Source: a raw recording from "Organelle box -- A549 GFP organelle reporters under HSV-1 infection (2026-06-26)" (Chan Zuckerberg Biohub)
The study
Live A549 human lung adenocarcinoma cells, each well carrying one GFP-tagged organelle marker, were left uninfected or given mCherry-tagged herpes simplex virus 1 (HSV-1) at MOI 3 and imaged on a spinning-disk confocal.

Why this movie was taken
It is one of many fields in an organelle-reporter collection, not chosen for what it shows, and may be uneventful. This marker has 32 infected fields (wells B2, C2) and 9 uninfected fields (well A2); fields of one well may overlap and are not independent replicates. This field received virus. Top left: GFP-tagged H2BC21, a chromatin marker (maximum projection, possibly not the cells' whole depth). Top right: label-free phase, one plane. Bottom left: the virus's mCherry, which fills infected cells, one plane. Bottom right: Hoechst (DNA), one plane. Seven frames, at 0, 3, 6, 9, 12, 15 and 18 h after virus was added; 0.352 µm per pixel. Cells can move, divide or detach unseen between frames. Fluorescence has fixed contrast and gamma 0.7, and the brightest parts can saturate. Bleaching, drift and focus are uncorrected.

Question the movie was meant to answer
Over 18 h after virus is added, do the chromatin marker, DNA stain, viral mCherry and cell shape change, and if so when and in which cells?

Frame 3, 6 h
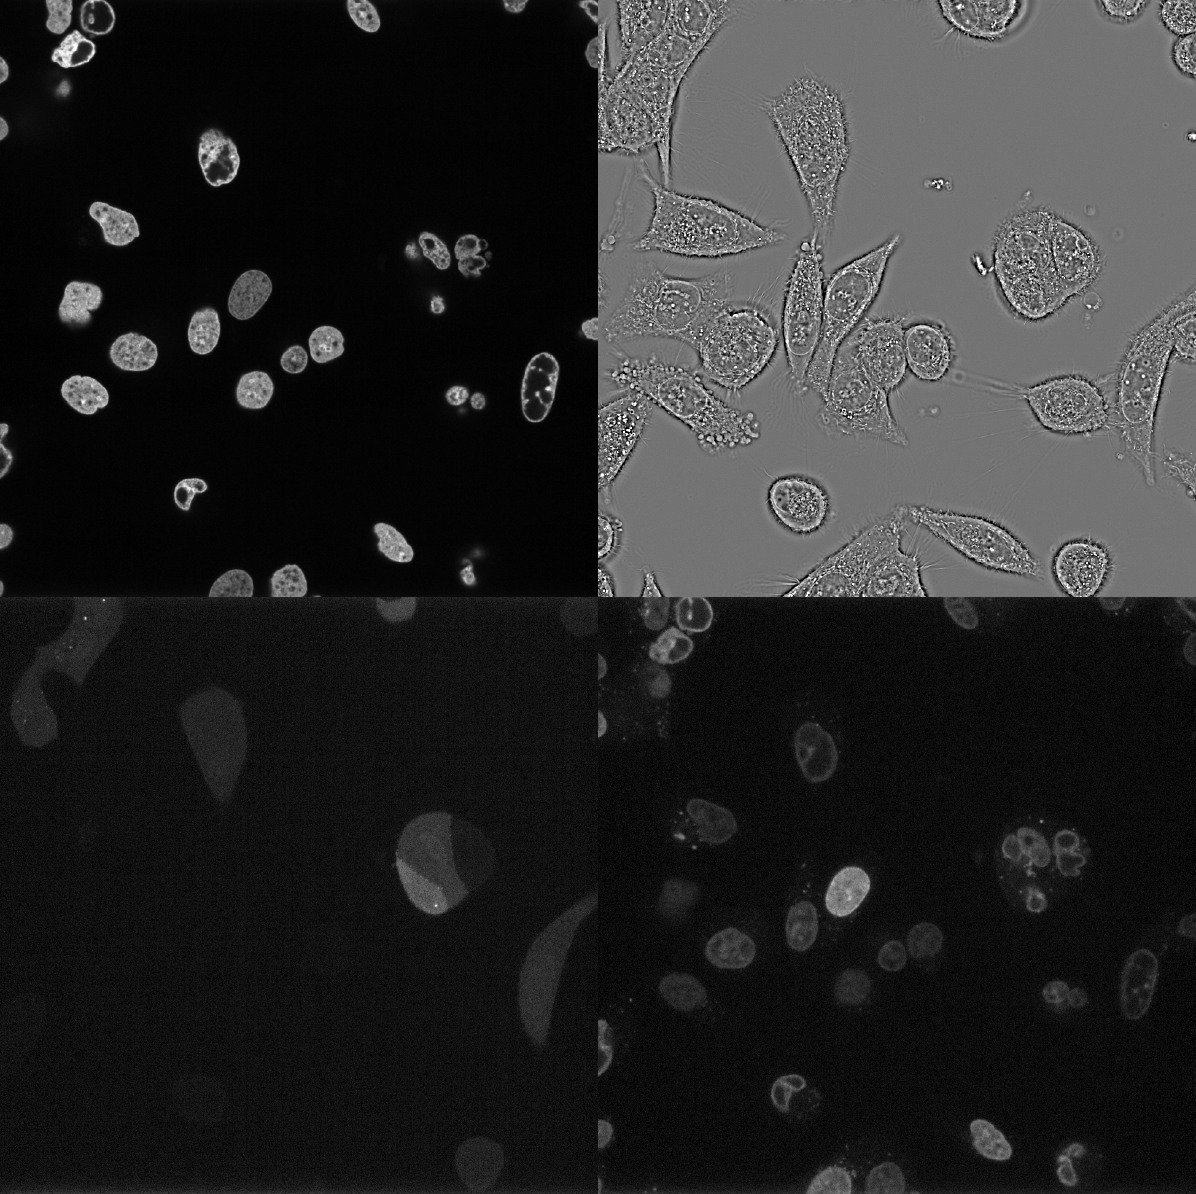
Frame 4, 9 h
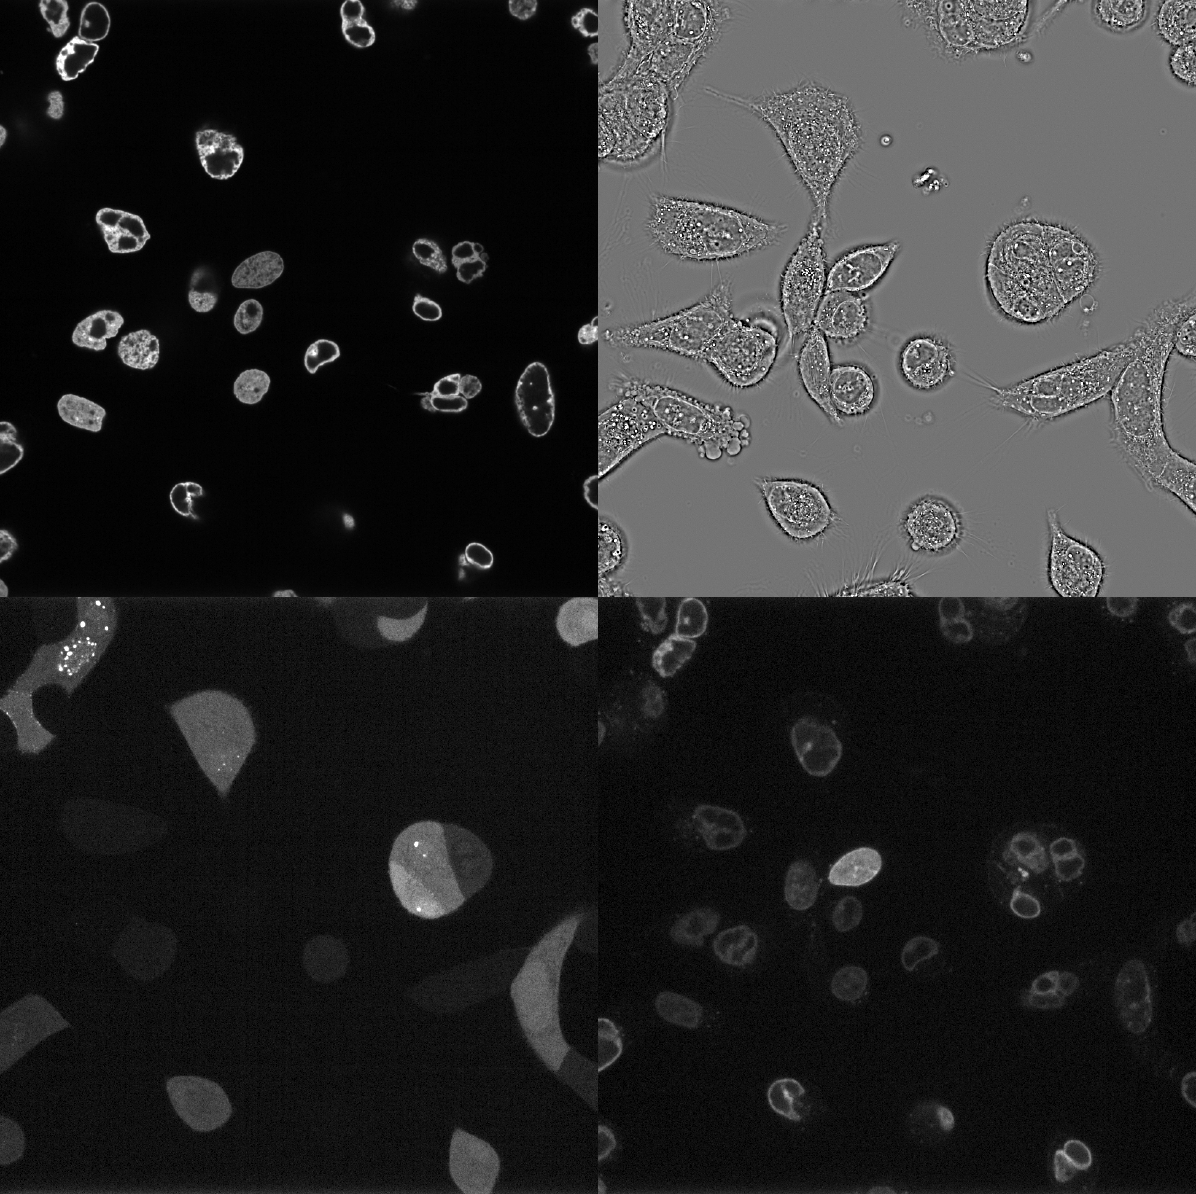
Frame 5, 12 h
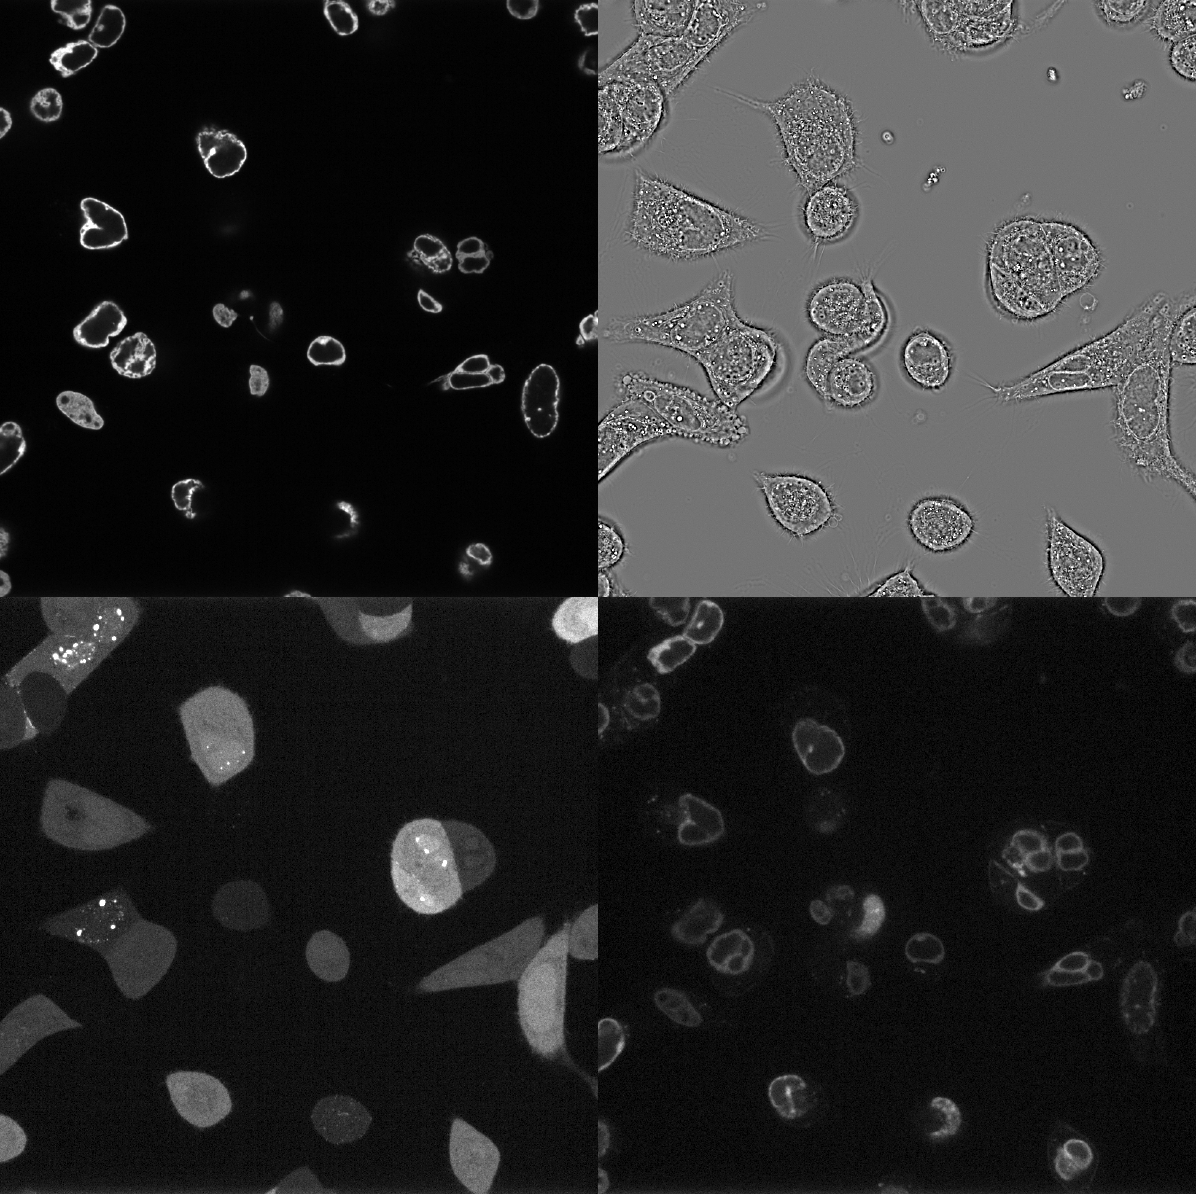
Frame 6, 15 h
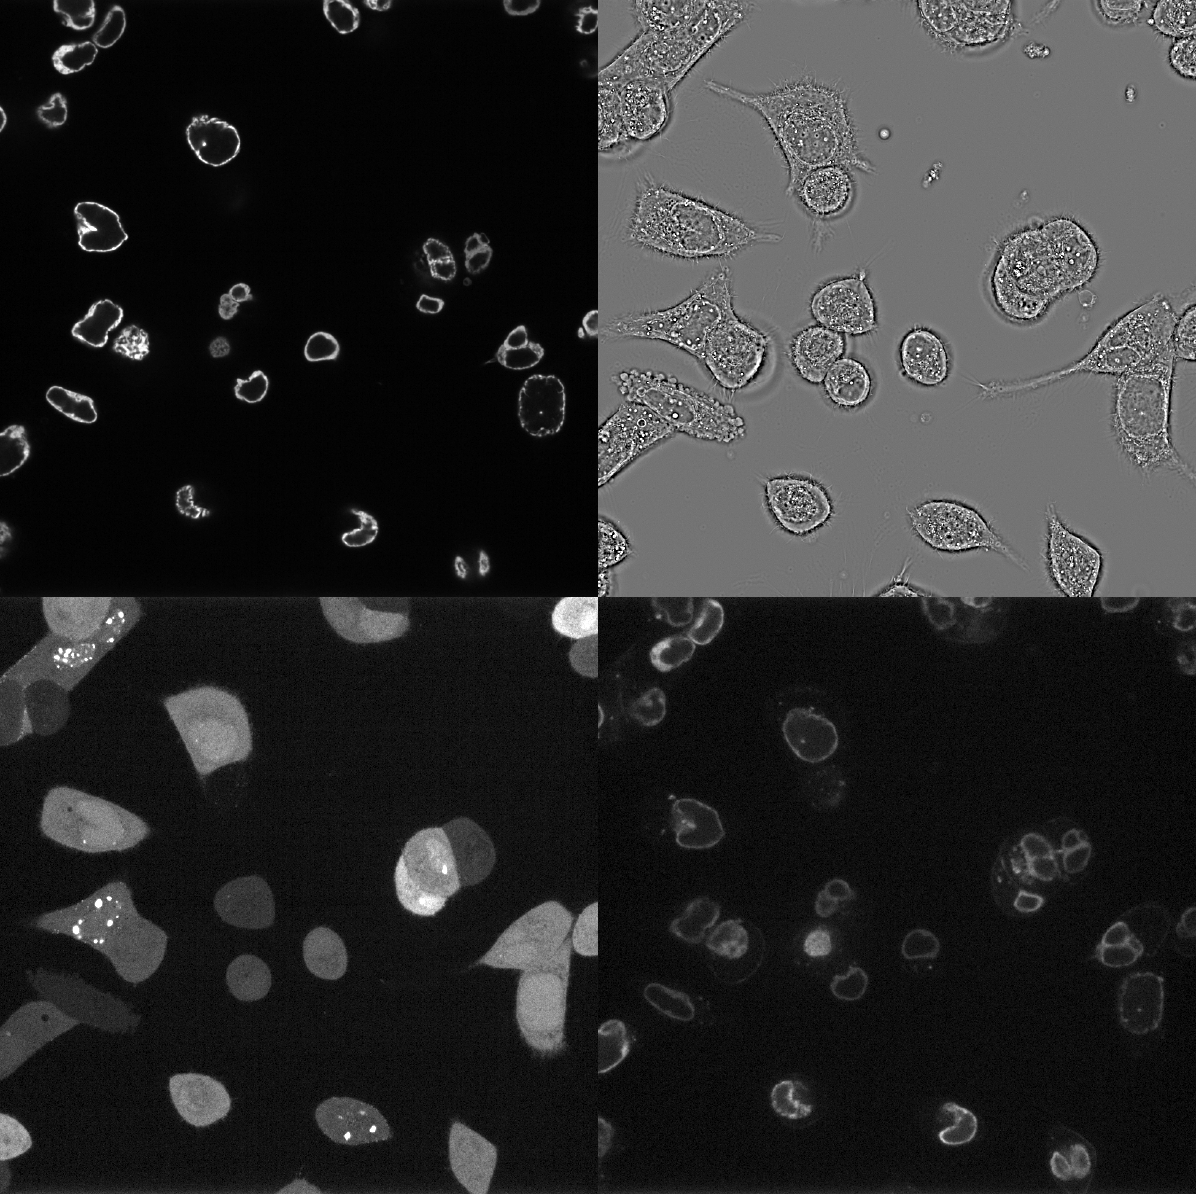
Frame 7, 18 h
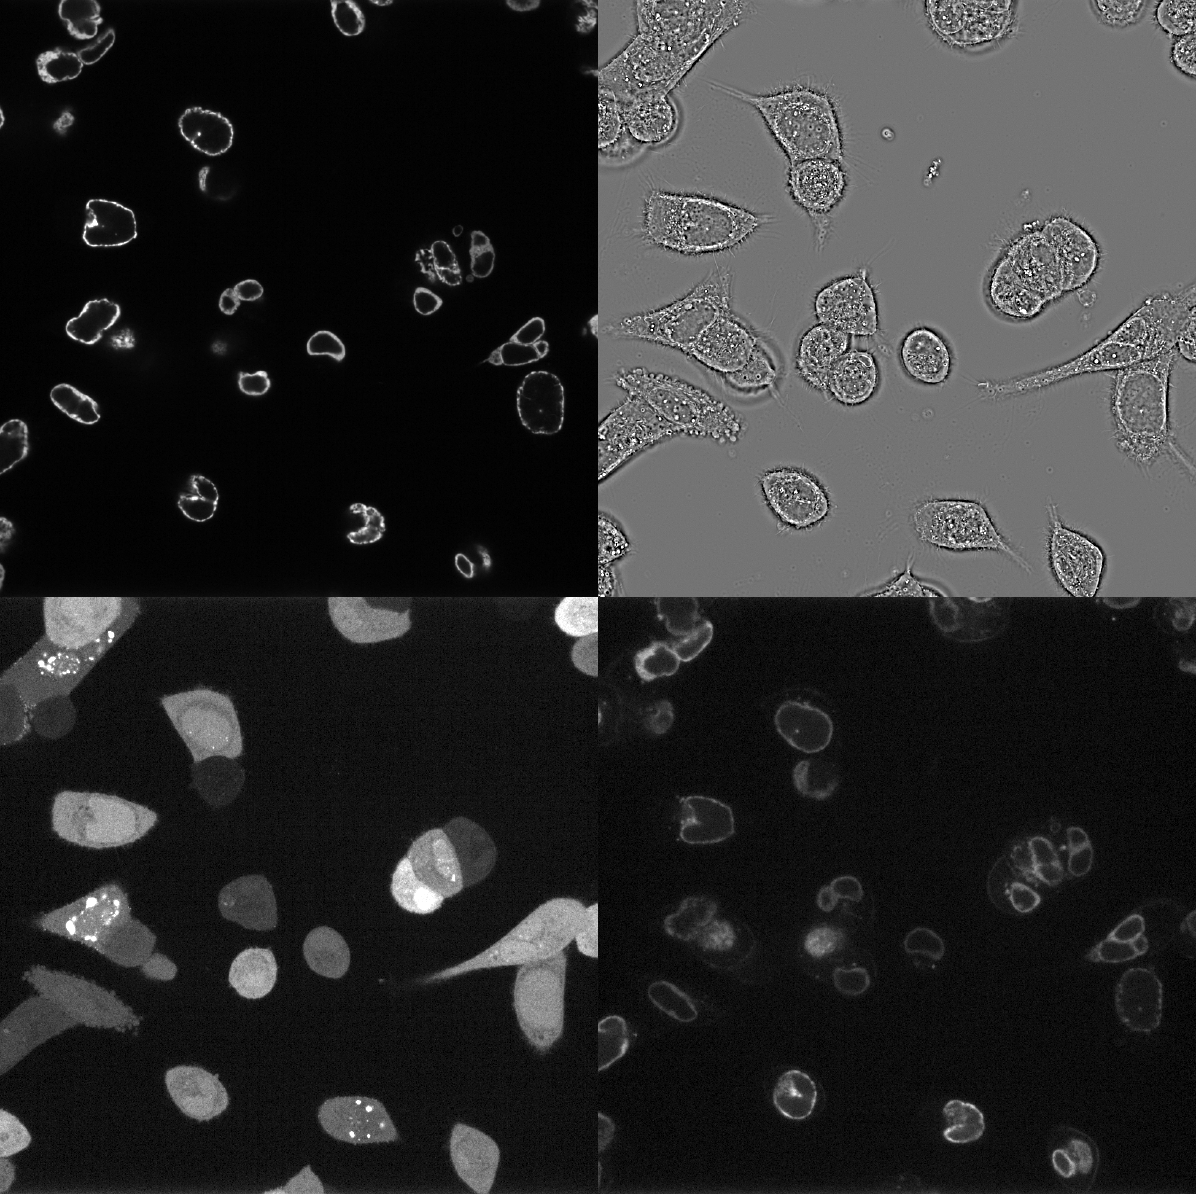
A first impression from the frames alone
Host chromatin clearing and viral reporter level are uncoupled in both directions between neighbouring cells. Seen: the left pair's left cell opens large H2B voids at 9 h with at most a trace of mCherry, and the blebbing cell is hollow while still faint at 15 h. The upper spindle cell is already bright at 9 h but stays partly filled until 12 h. Known: HSV-1 replication compartments can displace chromatin, and expression onset varies between cells. Inference: two partly independent clocks (genome replication against reporter accumulation), perhaps set by cell-cycle stage, number of active genomes or host chromatin state. Slow mCherry maturation could explain clearing before signal, but not a bright cell that stays filled.

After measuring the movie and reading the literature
Chromatin hollowing and viral signal mostly rise together
In herpes-infected lung cells, chromatin clearing and the virus's red signal began within the same three hours in 40 of 59 tracked cells, so the named neighbours differ modestly and do not show two uncoupled clocks.

The tests that would settle the reader's idea cannot be run here: a replication-compartment label, a cell-cycle reporter, denser sampling and blocked viral DNA synthesis. What can be tested is whether chromatin clearing and viral red part company within cells.

HSV-1 replication compartments push host chromatin to the nuclear rim, already shown live with tagged H2B (PMC6832731). I measured void and mCherry in four infected and two uninfected fields.

Two named cells behave as described. The pair's left cell opens voids at 9 h (0.22) without demonstrable red; the blebbing cell is hollow at 15 h (0.62) while faint. The upper spindle cell was the decisive one, because slow mCherry maturation cannot explain a bright cell that stays filled. It was not filled: 39% void at 6 h, when red first became clear, and 49% at 9 h, with a matching rim in single-plane Hoechst. It clears more slowly per unit of red, a modest difference.

In the population, void and red cross their thresholds in the same three-hour interval in 40 of 59 tracks, red first in 15 and void first in 4; shuffled cells give about 27%. A more sensitive red threshold lowers the same-interval count to 29 of 52, with red first in 21 and void first in 2, so red often leads slightly. Of 368 hollow nuclei, 366 carry detectable red. No large bright nucleus is filled (0 of 180); the 13 bright filled objects are all small. The order depends on thresholds.

These results fit one infection programme with variable start times, plus saturating void, nuclear geometry and coarse sampling. The cause is inferred; no viral DNA is labelled.

Not everything fits. Red explains only 19% of void variance among red cells, and each cell keeps an offset (rho 0.70 after size, shape and H2B brightness), repeated in Hoechst (0.73). But uninfected nuclei keep a similar offset (0.53), and in large nuclei it weakens with time, so ordinary nuclear shape may account for much of it.

The maximum projection could hide voids in small or rounded nuclei and create apparent filling; it cannot easily create hollow rims, which the single Hoechst plane also shows. Three-hourly frames could hide lags under three hours.

Published work reports genome-number-dependent mCherry (PMC5161387) and loosely linked viral timings in single cells (PMC10901367). What is left is a per-cell count of H2B void against a cell-filling reporter, which I did not find in print: a new instance of known heterogeneity, of low interest.

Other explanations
1. Two partly independent clocks. For: residual persistence 0.70 at 3 h, 0.55 at 6 h, 0.51 at 9 h, also in single-plane Hoechst core/rim (0.73). Against: coupled onsets, no large bright filled nuclei; uninfected nuclei also keep a void offset (rho 0.53), and in large infected nuclei persistence fades to 0.32 (interval -0.08 to 0.63, 28 pairs) at 9 h. About 0.10. The deciding tests (ICP8 and cell-cycle labels, denser sampling, synthesis block) cannot be run here.
2. Geometry, focus or projection alone. For: all 13 bright filled objects are small; void correlates with area (rho 0.58); GFP is a maximum projection and mCherry one plane. Against: single-plane Hoechst shows rims; large nuclei still vary (SD 0.10-0.14 per mCherry bin). About 0.08 as sole cause of the scatter, and likely a contributor.
3. Slow mCherry maturation alone. Fits void-before-red but not red-before-void (15 of 59). About 0.04.
4. Bleed-through, drift, bleaching: uninfected fields show neither rise.

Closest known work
Nearest: PMC6832731 (opened in passages): live EYFP-ICP4 HSV-1 with Hoechst (Vero) or H2B-ECFP (B cells); compartment enlargement and chromatin marginalisation are concurrent. Same: H2B displaced as a viral signal grows. Differs: a compartment protein, not a cytosol-filling reporter, and no cell-to-cell lag found in the passages read.
PMC5161387 (opened): mCherry from HSV-1 varies between cells, correlates with the number of replicating genomes and with late gene expression. Differs: no chromatin readout.
PMC10901367 (opened): early YFP onset predicts late red onset weakly (R2 0.23 neurons, 0.22 Vero). Same: loosely linked timings within cells. Differs: two reporters, no chromatin.
PMC7948757 (opened): cells at one time are at different stages. PMC5676043 (opened): cell-cycle position predicts onset of expression. PMC10374626 (opened): cell state and HSV-1 heterogeneity, fixed HeLa. PMC11369692 (opened): compartments that fail to expand in calcium-reporter cells. PMC5671993 (not opened; abstract): onset varies by more than 3 h.
Left as new: only the per-cell count of H2B void against a cell-filling viral reporter in A549 cells.

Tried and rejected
Large bright filled nuclei, the key evidence for two clocks: 0 of 180. A fixed order of events over 16 threshold pairs: rejected. A single void-to-mCherry curve: rejected, R2 0.19. My own first reading that faint red preceded voids in the left-pair and blebbing cells: withdrawn, since their values (1.8, 2.3) lie under the control 99th percentile of 2.64. The 4 void-first tracks rechecked with sensitive red: 3 already had red above that percentile in the void frame (3.8, 3.6, 4.5), the fourth was borderline (2.4). Two sensitive-threshold tracks with extreme lags (-9, +12 h) were not checked by eye. Automatic tracks were only partly viewed; the left-pair cell's 0 and 3 h matches are uncertain; 3 of 131 nuclei at 0 h gave false voids. A check stopped at a formatting error and its remainder was rerun in a check.

